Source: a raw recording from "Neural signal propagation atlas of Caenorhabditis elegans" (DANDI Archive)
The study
The authors activate head neurons one at a time with a cell-sized two-photon spot in immobilized, awake C. elegans, image calcium across the head, and ask how activity passes between neurons and how this compares with the anatomical wiring.

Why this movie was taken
It is an excerpt of one recording of many, collected to measure responses to stimulation for many neuron pairs; it was not chosen for what it shows. The animal is an L4 larva (worm 63), wild-type background, strain AML462, with nuclear GCaMP6s (brighter = more calcium) and the light-activated actuator GUR-3/PRDX-2 throughout its neurons. Left: fluorescence; small spots are neuronal nuclei, much larger blobs probably not neurons. Right: dF/F against the first 7 s, orange up, blue down, saturating at ±100%, each frame averaged with the one before. A ring marks the laser's aim from 3 s before a pulse, red during it. Pulses: 7.3-7.8 s at AVER; 38.1-38.6 s at an unidentified neuron. Each frame is a maximum projection of about 25 planes, 2 per second, 0-58.49 s, so depth is lost. Scale not recorded. Motion and bleaching are uncorrected: movement gives paired orange and blue edges, and a flash only during a pulse can be artefact.

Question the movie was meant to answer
Does calcium change in the targeted neuron or in other neurons after each pulse, and if so where, when and in which direction?

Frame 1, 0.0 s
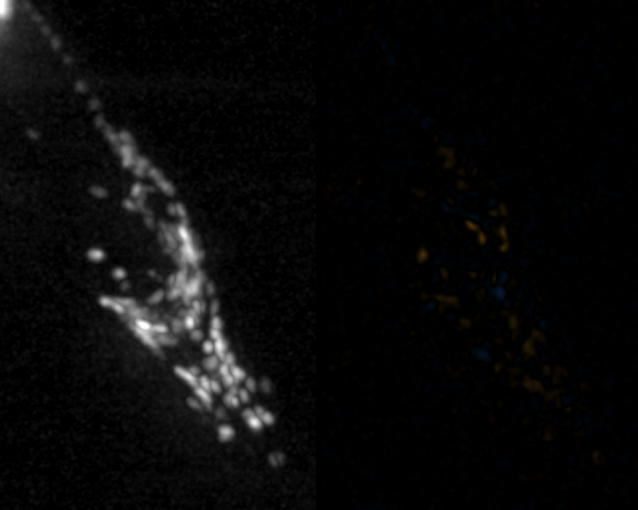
The head nervous system of this L4 worm is at rest with respect to the experiment: no pulse has been given, so any activity now is spontaneous. GCaMP6s in the nuclei shows the neurons packed into ganglia around the pharynx. The single-file nuclei trailing away from them are probably ventral cord motor neurons, which would put the nose at the opposite end. The axons and nerve ring, where most head synapses lie, are unlabelled, so communication must be inferred from calcium in the nuclei, which follows electrical activity with a lag.

The first target, AVER, is the right-hand AVE, a premotor interneuron. In other work AVE synapses onto A-type motor neurons and promotes backward movement alongside AVA. Light acting on GUR-3/PRDX-2 should depolarize AVER and let calcium in; chemical synapses, gap junctions or neuropeptides could then excite or inhibit its partners.

Baseline calcium appears fairly steady. Nuclei differ in brightness, but that may reflect expression or depth as much as activity. The dF/F shows only weak, scattered rises and falls, well below saturation and without a coordinated pattern. These could be ongoing activity in an awake animal, noise or slight tissue movement, and they set the level a response must exceed.

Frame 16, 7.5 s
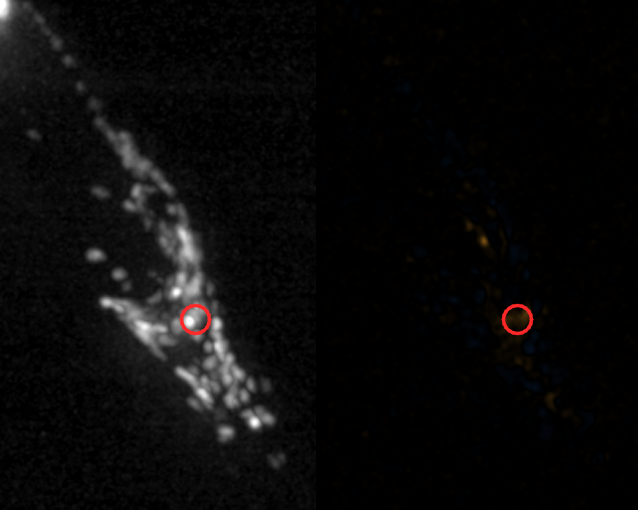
AVER is now being driven. The half-second pulse is on, so light acting on GUR-3/PRDX-2 should be depolarizing the neuron and opening its calcium channels. Inside the ring, the nucleus nearest the laser's aim, most likely AVER, is about 50% brighter than just before the pulse, although dF/F, averaged with the previous frame, shows only a faint haze. Dark tissue in the ring brightens even more, so much of this is laser light. Nuclear GCaMP6s lags behind voltage, so only a rise that outlasts the pulse would show that AVER was activated.

Before the pulse most of the network stayed quiet, with dF/F near zero. The exception is one nucleus just noseward of AVER, which lost about 30% of its signal between the first 2.5 s and 5-7 s; this fall was under way before any light and cannot be a response. No partner clearly responds yet. A small rise among the nuclei farther back, toward the ventral cord, and another toward the nose have weak falls close beside them, so slight tissue movement explains them at least as well as transmission.

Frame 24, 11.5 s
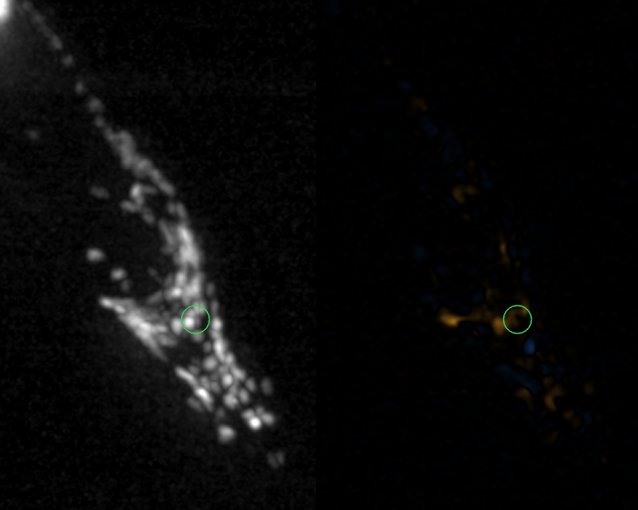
Calcium is now raised at AVER's stimulation site and climbing across the head. The flash that filled the ring through 8.0 s is gone by 8.5 s, so that part was laser light. The nucleus nearest the aim, most likely AVER, stays about 40% above its pre-pulse level from 8.5 to 11.5 s, several times its earlier scatter, as real calcium entry would. A second nucleus inside the ring, toward the cord, holds a rise of about 30%, and one just outside the ring nearly doubles by 11.5 s. So close to the spot, direct light on the neighbours is as plausible as synaptic or electrical transmission from AVER.

In the cluster across the head, a rise of about 20% dates from the pulse, is clear by 9.5 s and has doubled the signal by 11.5 s. Without a matching fall beside it, calcium is likelier than movement. The build-up would suit synaptic or peptide signalling plus nuclear lag, but spontaneous activity is possible. The nucleus just noseward of AVER keeps dimming no faster than before the pulse, so AVER's activation is unlikely to be the cause. Crescent-shaped changes farther noseward and rearward look more like drift. The earlier rise toward the ventral cord vanished by 9.0 s, so it was not a sustained response.

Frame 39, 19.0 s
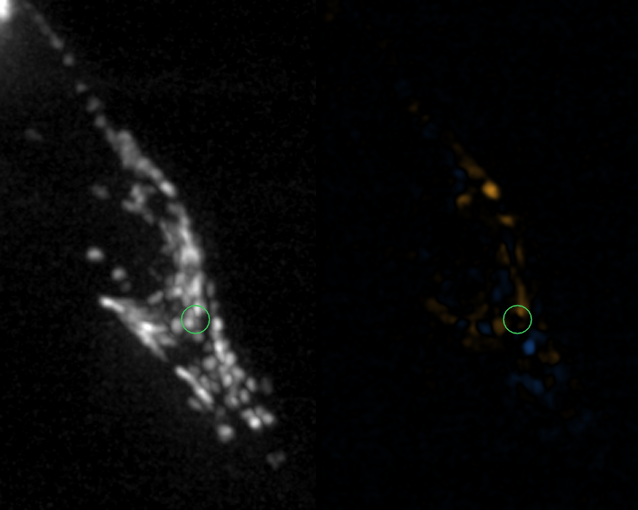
The early calcium rise across the head from AVER is subsiding, while a separate neuron toward the ventral cord becomes active. The cluster's rise peaks at about 12.5 s, stays strong to about 13.0 s, then fades and is weak by 19.0 s, so this was a transient, with calcium probably being cleared as drive ended. The nucleus nearest AVER's aim falls back toward baseline by about 17-19 s. Its neighbours outlast it: the one just outside the ring stays high to about 16 s before weakening, and the one inside the ring toward the cord keeps climbing, to about 60-70% by 18-19 s. Neurons at one site thus clear or sustain their calcium very differently.

The new rise is in one nucleus where the ganglion narrows toward the cord. It is faint at 16.5 s, strong by 18.0 s and sustained at 19.0 s; the nucleus itself brightens and no equal fall lies beside it, favouring calcium over movement. The site could be the retrovesicular ganglion, which contains A-type motor neurons, but a delay of some nine seconds is long for direct synaptic drive. Slow peptide or multi-step signalling could explain it, as could spontaneous activity.

The nucleus noseward of AVER goes on fading in place, continuing its pre-pulse decline: its calcium may be falling spontaneously, or it may be leaving the imaged depth. Paired edges elsewhere suggest drift.

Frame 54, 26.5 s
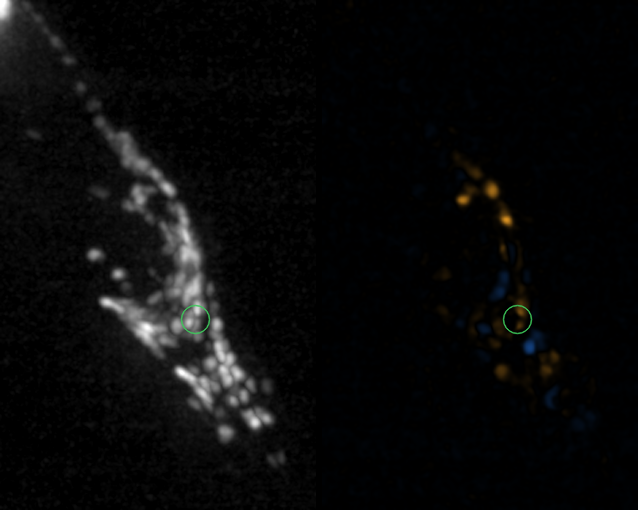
Activity near the ventral cord is now shared by several neurons. The nucleus that lit up before 19.0 s stays raised, apart from a brief dip near 20.0 s. A neighbour closer to AVER climbs quickly by 20.0 s and peaks around 24-25 s, while a third, across from them, strengthens more gradually. All three remain high at 26.5 s with no equal falls beside them, so sustained calcium entry is likelier than movement.

The nucleus nearest AVER's aim and the cluster across the head are back at baseline, so neither appears to be sustaining this activity. The nucleus inside AVER's ring on the cord side is still 70-90% above its starting level, a long rise dating from the pulse, so prolonged output from the stimulated site cannot be excluded. Coupled neurons or shared input, perhaps in a spontaneous network state, could also sustain the cord group.

Toward the nose, one compact nucleus rises from about 23.0 s and a group across from it begins to recover and rise over the same seconds, probably too late for direct transmission. The dim nucleus beside AVER persists, and a fall just rearward of AVER deepens; inhibition or drift could explain either.

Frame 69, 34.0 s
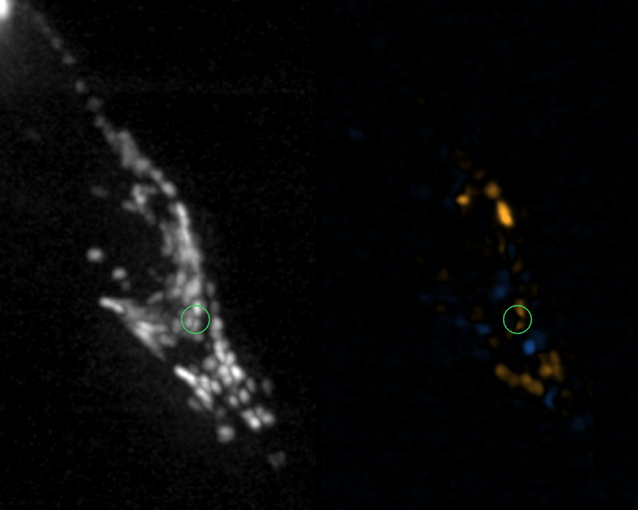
The neurons near the ventral cord are no longer changing together. The one closest to AVER becomes steadily more active, its signal strengthening and lengthening toward the cord by 29.0 s and reaching its strongest by 34.0 s; an adjacent nucleus may have joined it. The other two stay raised, but the middle one weakens by 34.0 s. Such divergence argues against one shared drive holding all three at the same level, and is more consistent with cell-specific inputs or calcium kinetics.

Toward the nose, the rise that began in one compact nucleus extends along its row, with neighbours joining between 28.0 and 30.0 s and staying up, while a group across from them also strengthens. Slow recruitment of neurons is possible, but the gradual spread and the persistent crescent-shaped fall nearby make tissue drift a serious alternative.

The nucleus nearest AVER's aim is at or slightly below baseline, but its neighbour inside the ring stays close to double its starting level, having risen without a break since the pulse. The dim nucleus noseward of AVER is unchanged. The rises that began long after the pulse are probably spontaneous, so the second stimulus will meet an already active network.

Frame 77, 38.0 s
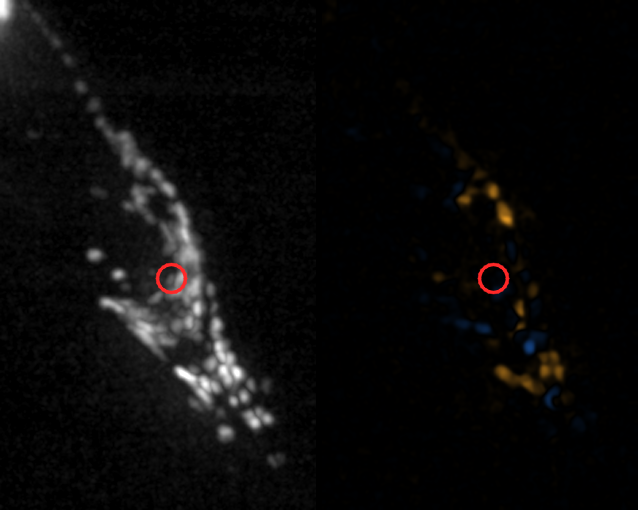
The second target, an unidentified neuron rearward of AVER, is now being driven but shows no calcium rise yet. This frame catches only the start of the pulse and is averaged with the one before, so an early response would be diluted, and nuclear calcium lags anyway. Its baseline was not flat: the fall noted rearward of AVER reaches the edge of the target's site and has only partly recovered since 35 s, before any light. An off-centre nucleus inside the ring is itself about 13% below its starting level. A later small rise here could therefore include continued recovery, whether from inhibition or drift, and a response could be hidden because it starts from below zero dF/F.

The neurons near the ventral cord remain active, although the strongest one eases by 38.0 s, perhaps as its excitation wanes. Weak rises spread among the nuclei leading into the cord, but they were already appearing at 37.5 s, so the pulse did not start them; slight movement or spontaneous motor activity is likelier.

The raised noseward groups and the dim nucleus beside AVER barely change, giving a fairly stable but non-resting background.

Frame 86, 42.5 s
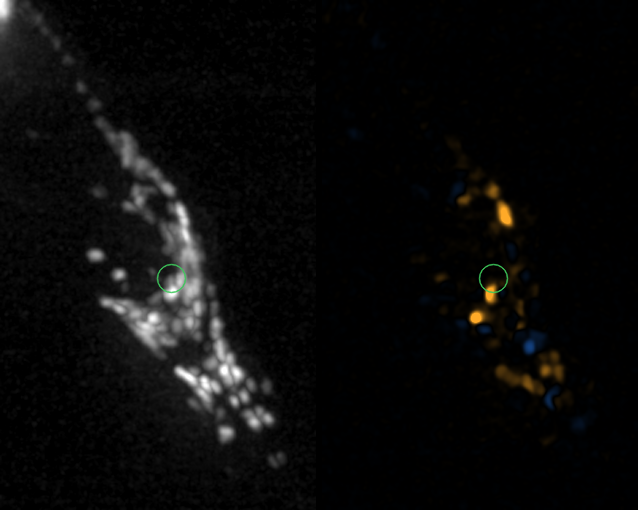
The second target's site responds almost at once, and two neurons just noseward of it become strongly active about two seconds later. A faint haze around the ring at 39.0 s is gone by 40.0 s, as expected for laser light. Two nuclei lie inside the ring. The brighter, off-centre one is about a third above its pre-pulse level from 39.5 s, after the light has ended, and holds most of that to about 42 s; because it had dimmed earlier, this barely shows in dF/F. It is the only neuron to step up so early, as direct activation would predict, although recovery from its earlier dimming may contribute. The fainter nucleus nearest the aim stays flat to 42.0 s, so which one is the target is uncertain.

Calcium starts climbing at about 40.5 s in a nucleus centred just noseward of the ring and in a compact one farther noseward and across the head. By 42.5 s the first has nearly tripled and the second quadrupled. The nuclei themselves brighten without new matching falls, so movement is unlikely. Their nearly simultaneous onset suggests electrical coupling or shared input, and the delay could reflect transmission from the stimulated site plus nuclear lag, but coincident spontaneous activity is possible.

The strongest neuron near the ventral cord rises again, so its easing at 38.0 s was only brief. The noseward groups change little, so the new activity is local.

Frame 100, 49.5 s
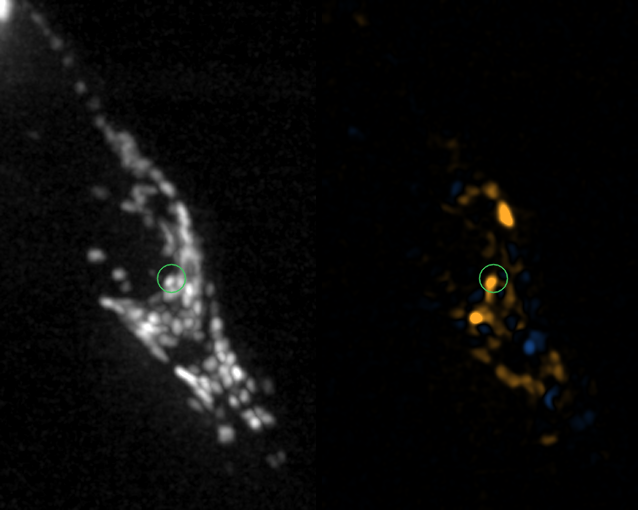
Calcium activity beside the second target appears to pass from one neuron to its neighbour. The nucleus just noseward of the ring stays strong to about 45.0 s, then wanes. The nucleus nearest the aim, inside the ring, begins to rise at about 44 s and has tripled by 49.5 s, when the signal is concentrated there. From about 46 s both nuclei can be seen side by side, one fading as the other brightens, so these are two cells with offset calcium transients rather than one nucleus sliding rearward.

The inner nucleus is the best placed to be the target, but its rise starts some six seconds after the pulse, late for direct drive, so slow actuation, feedback from excited neighbours or spontaneous activity remain possible. The off-centre nucleus in the ring, which stepped up at the pulse, has lost much of that rise by about 49 s, a brief response of the kind a half-second stimulus might give.

The compact neuron stays near the display limit, implying continued drive or slow calcium clearance. Weak rises spread around it, perhaps through recruitment or drift, and a nucleus at the noseward tip of the cluster across the head joins from about 46.5 s, nearly doubling by 49.5 s. The neurons near the cord remain active.

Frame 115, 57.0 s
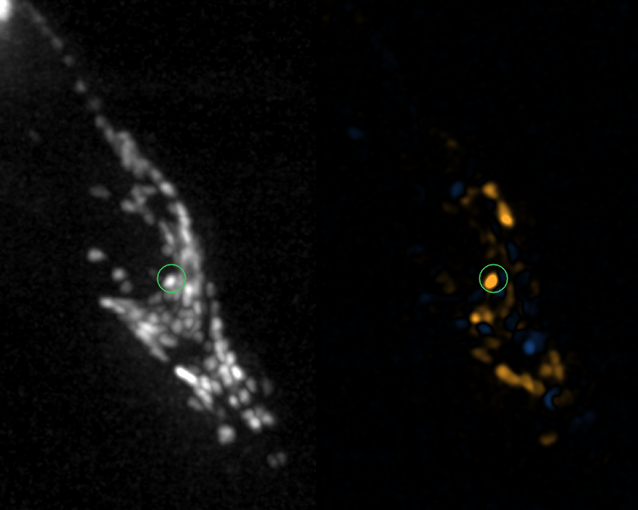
The neuron inside the second target's ring is now in a sustained high-calcium state, while its earlier-active neighbours recover. Its nucleus reaches about four times its starting signal by 50-51 s, then holds level through 57.0 s, almost 19 s after the pulse. Such a plateau suggests continuing depolarization or recurrent input, although slow calcium clearance could contribute. The nucleus just noseward of the ring has lost most of its signal by about 52 s and is at baseline by about 56 s. The compact neuron farther noseward stays strong until about 53 s and fades steadily to 57.0 s without shifting, as expected if its drive ended and calcium was being cleared. These different time courses argue against the simple shared drive or tight coupling I suggested from their onset.

The nucleus at the cluster's noseward tip stays near double its starting signal to about 55.5 s before easing. The strongest neuron near the ventral cord weakens modestly, while the noseward rises and the dim nucleus beside AVER persist, the latter in a decline that began before either pulse. The second pulse was thus followed by a prompt, modest rise in one nucleus at its site and then a local sequence of larger ones, but with the network already active, one trial cannot separate evoked from spontaneous activity.

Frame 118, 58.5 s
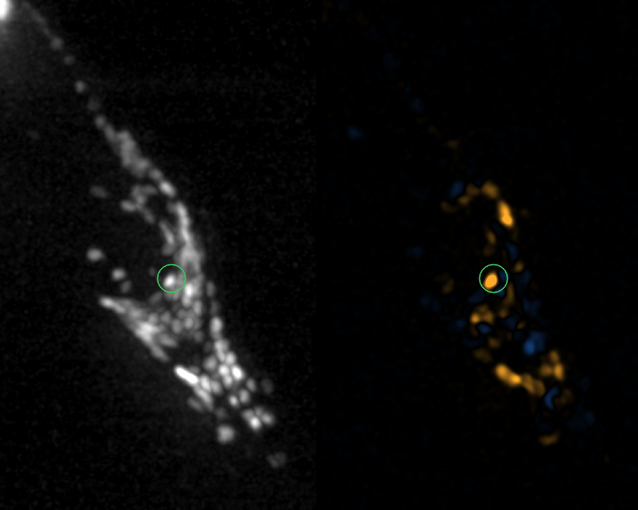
The neuron inside the second ring holds its high-calcium state to the end of the recording, about 20 s after the pulse, with no clear decline. The centre of its nucleus is close to the display limit, so a slow fall could be hidden there, but its dimmer flank is also level. A half-second of light would be unlikely to sustain this alone; lasting depolarization, recurrent input or slow calcium clearance would be needed.

The compact neuron noseward of it continues its gradual recovery. Near the ventral cord, the middle neuron also loses some calcium while the one closest to AVER stays high, again pointing to cell-specific inputs or kinetics. The noseward rises and the dim nucleus beside AVER hardly change.

The recording thus ends with the network still away from its starting state. AVER's pulse was followed by modest rises at its own site that outlasted the light and by a transient across the head; the second was followed by a prompt small rise in one nucleus in the ring and by larger, delayed rises beside it. Repeated trials would be needed to establish which changes were evoked.

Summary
Head neurons communicate through synapses, gap junctions and neuropeptides, and their activity is read here as nuclear calcium, which lags behind voltage. The network began mostly quiet. After AVER's pulse at 7.3-7.8 s, the nucleus nearest the aim stayed about 40% up for four seconds and recovered by about 17-19 s; a neighbour in the ring climbed to nearly double by about 28-30 s and then slowly declined. A cluster across the head rose clearly by 9.5 s, peaked at about 12.5 s and was weak by 19.0 s. Neurons near the ventral cord then became active from about 16.5 s, diverged in strength by 34.0 s and stayed raised to the end. A noseward row rose from about 23 s and, comparing 34.0 with 58.5 s, strengthened slowly, although drift may contribute.

After the second pulse (38.1-38.6 s), an off-centre nucleus in the ring stepped up by about a third by 39.5 s. A nucleus just outside the ring and a compact neuron rose from about 40.5 s. The nucleus nearest the aim followed from about 44 s and held a plateau from about 50 to 58.5 s, while the other two faded. Lasting activity probably reflects sustained depolarization, recurrent input or slow calcium clearance.

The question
Probably yes for both sites. After the first pulse, the likely AVER nucleus rose about 40% and stayed up after the laser light had gone (8.5-11.5 s). A neighbour in the ring, one just outside it and the cluster across the head rose too, making them candidate partners, though the nearest ones may have caught light directly. No decrease can be tied to AVER: the nucleus just noseward of it fell by about three quarters, but the fall began before the pulse.

After the second pulse, the earliest rise was in an off-centre nucleus inside the ring (39.5 s). Two nearby neurons rose about two seconds after the pulse (40.5 s), and the nucleus nearest the aim about six seconds after it (44 s), staying high (58.5 s). Which ring nucleus is the target is unclear. Calcium clearly changed; causation is unproven, because each target was stimulated once and unrelated activity was already under way.

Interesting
1. Neighbours near the second target had staggered calcium rises: a small prompt step, two large transients, then a plateau. This could be a local relay ending in a long-lived active state. I am fairly confident of the order, but not of transmission. Repeated and sham pulses, silencing the early neurons and voltage imaging would test it.

2. Neurons near the ventral cord entered long active states but diverged, the one closest to AVER staying strongest. They could belong to a spontaneous motor state with cell-specific persistence. I am confident of the sustained rises, but not of cell identity or cause. NeuroPAL identification, longer unstimulated recordings and silencing AVA/AVE would help.

3. At AVER's site the likely target recovered within about ten seconds, whereas a neighbour in the same ring went on rising for about twenty. Prolonged input, perhaps peptidergic, or slower calcium clearance after direct light are possible; I am confident of the two time courses, but not of which cell is AVER. Pulses aimed slightly off each nucleus should come first, then repeated AVER stimulation in wild-type and *unc-31* animals, which have impaired dense-core vesicle release, remembering that evoked synaptic vesicle release is also reduced in this mutant [PMC11838871].

